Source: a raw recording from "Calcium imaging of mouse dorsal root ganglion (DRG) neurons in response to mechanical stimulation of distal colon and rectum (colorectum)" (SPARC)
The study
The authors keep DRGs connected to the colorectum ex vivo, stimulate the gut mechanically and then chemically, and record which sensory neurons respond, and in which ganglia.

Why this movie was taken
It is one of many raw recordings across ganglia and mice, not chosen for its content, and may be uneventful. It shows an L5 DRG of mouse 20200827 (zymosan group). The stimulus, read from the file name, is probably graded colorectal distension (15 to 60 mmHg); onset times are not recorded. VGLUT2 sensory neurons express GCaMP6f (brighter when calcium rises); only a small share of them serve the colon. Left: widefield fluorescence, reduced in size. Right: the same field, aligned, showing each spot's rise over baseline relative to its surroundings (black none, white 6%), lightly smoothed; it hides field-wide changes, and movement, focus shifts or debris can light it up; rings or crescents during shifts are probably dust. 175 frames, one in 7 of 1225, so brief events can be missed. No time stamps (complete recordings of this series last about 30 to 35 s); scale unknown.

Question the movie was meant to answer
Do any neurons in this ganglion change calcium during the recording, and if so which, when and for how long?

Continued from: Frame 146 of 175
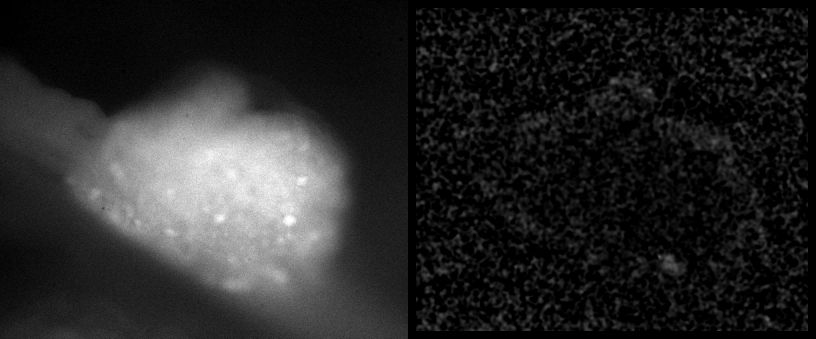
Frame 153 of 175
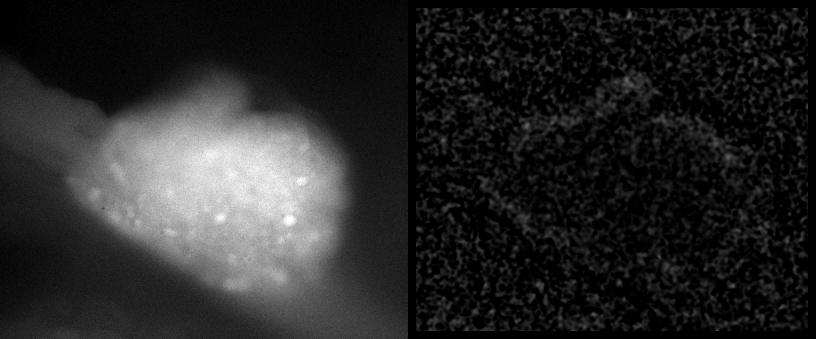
The neuron nearer the rounded end of the lower flank passes the test set for it. Its patch peaks early, at about 2.4% in the raw fluorescence, holds its place, and declines unevenly to a faint remnant in the current frame. From first build-up to this point its two-humped episode lasts roughly three seconds. Two bursts of action potentials followed by calcium clearance would look like this, and the field stays steady throughout, so displacement is unlikely. The signal is blurred and seen in one episode only, which leaves it less secure than the repeating neuron on the nerve side, and nothing ties it to distension.

The ganglion's edges keep changing. The small spot I thought might be a soma inside the upper rounded margin does not hold its place: the brightest point now lies farther along that edge, which favours movement over calcium in one cell. A faint strip also emerges along the nerve-side part of the lower flank, following the contour, after the candidate has begun to fade. The bright interior somata stay quiet.

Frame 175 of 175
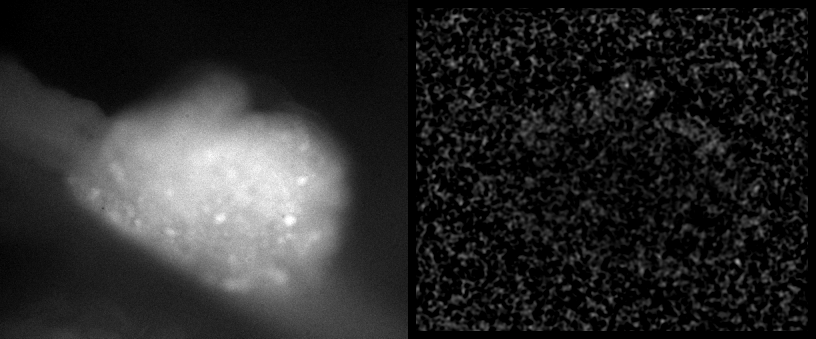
The ganglion ends the recording with no sensory neuron showing a clear discharge over the last four seconds or so. The repeating lower-flank neuron stays at rest. At the site of the other, blurred candidate, nearer the rounded end, faint signal returns late in the interval, but it is too close to the grain to count as another burst.

The rim signal is now nearly continuous: the upper lobe and the band inside the upper rounded margin stay raised, and a faint strip along the lower flank comes and goes. The band's brightest point wanders, and a darker zone lies just outside it, as a slight inward shift or focus change of that edge would produce. Calcium held in fixed somata fits less well. The stronger grain in the last frame extends well beyond the tissue and is not neuronal.

Overall, one small lower-flank neuron very probably fired in three bouts and a second, blurred one probably fired late; an upper-interior cell remains a weak candidate. The movie shows no steady recruitment of many cells, though weak, brief or out-of-focus responses could be missed.

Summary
Sensory neurons in the L5 ganglion carry signals from the periphery to the spinal cord. In the few that serve the colorectum, stretch should trigger action potentials, calcium entry into the soma and a GCaMP6f rise that outlasts firing. Over roughly 30 to 35 seconds (timing estimated), one small neuron in the nerve-side half of the lower flank very probably did fire. Silent for the first nine seconds, it then showed repeated rises of about 2 to 4% at one fixed, soma-sized spot: a bout at about 9 to 13 seconds, one at about 17 to 20 seconds and one at about 21 to 24 seconds. It is not visible as a separate soma at rest.

A second, blurred source nearer the rounded end of the same flank rose by about 2% in two humps between about 25 and 28 seconds. A faint patch in the nerve-side interior came and went, most clearly at about 8 to 10 seconds. From about 16 seconds a rim of signal built up slowly along the ganglion's contour, probably through drift, bleaching or a focus change. The brightest interior somata showed no transient, but the very brightest saturates the raw view.

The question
Yes, at least one neuron very probably changes its calcium. The lower-flank cell rises at frames 51-52, 58-60 and 62-68, weakly at 83-84, again at 96-98 and 101-106, and at 121-130. Single rises last about 0.4 to 1 second and bouts about two to three seconds. Its events share one position, start fast and decay more slowly, and exceed the change of less than 1% that the small movements of the field should cause there. A single spike usually gives more than 3% in such neurons, and GCaMP6f returns to baseline within one to two seconds (PMC6513768), so few spikes would suffice. The second source (frames 136-153, about three seconds) is probable. The nerve-side interior patch (frames 41-52, fainter at 77-88 and 108-123) and a single spot beside a bright interior soma (frames 54-58) are weak. Without onset times, none can be tied to distension, and brief, deep or weak responses could be missed, as could field-wide changes.

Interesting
1. One small neuron fires in bouts several seconds apart. In an earlier study of this preparation only 0.9% of colorectal afferents lay in L5, all of the high-threshold type, and distension came in 5-second steps (PMC6513768). Initial silence followed by spaced bouts would suit such a cell, but so would ongoing activity of a somatic or injured neuron, perhaps raised by inflammation. I am confident that the signal comes from one place, fairly confident that it is firing, and unsure of the cause. A second recording of the same ganglion shows a weaker single rise at this site. Pressure logged with full-rate traces, pre-stimulus recordings, vehicle controls and nerve block with tetrodotoxin or lidocaine would help.

2. The nerve-side interior patch is weak here, yet the same place brightens repeatedly in that second recording. This suggests a real, out-of-focus neuron, perhaps one firing spontaneously. Confidence is low to moderate. Focusing at its depth and recording without a stimulus would test it.

3. The ganglion's contour changes slowly: signal lies outside the edge early on and inside it later. The colon could be pulling the ganglion through its nerve, the tissue could be swelling or drifting, or the rim could be bleaching less than the rest, since the ganglion dims by about 4%, mostly in the first ten seconds. I am fairly confident that it is not firing in single cells, but unsure of the cause. Logged pressure, focus stacks and a calcium-insensitive marker would separate these.

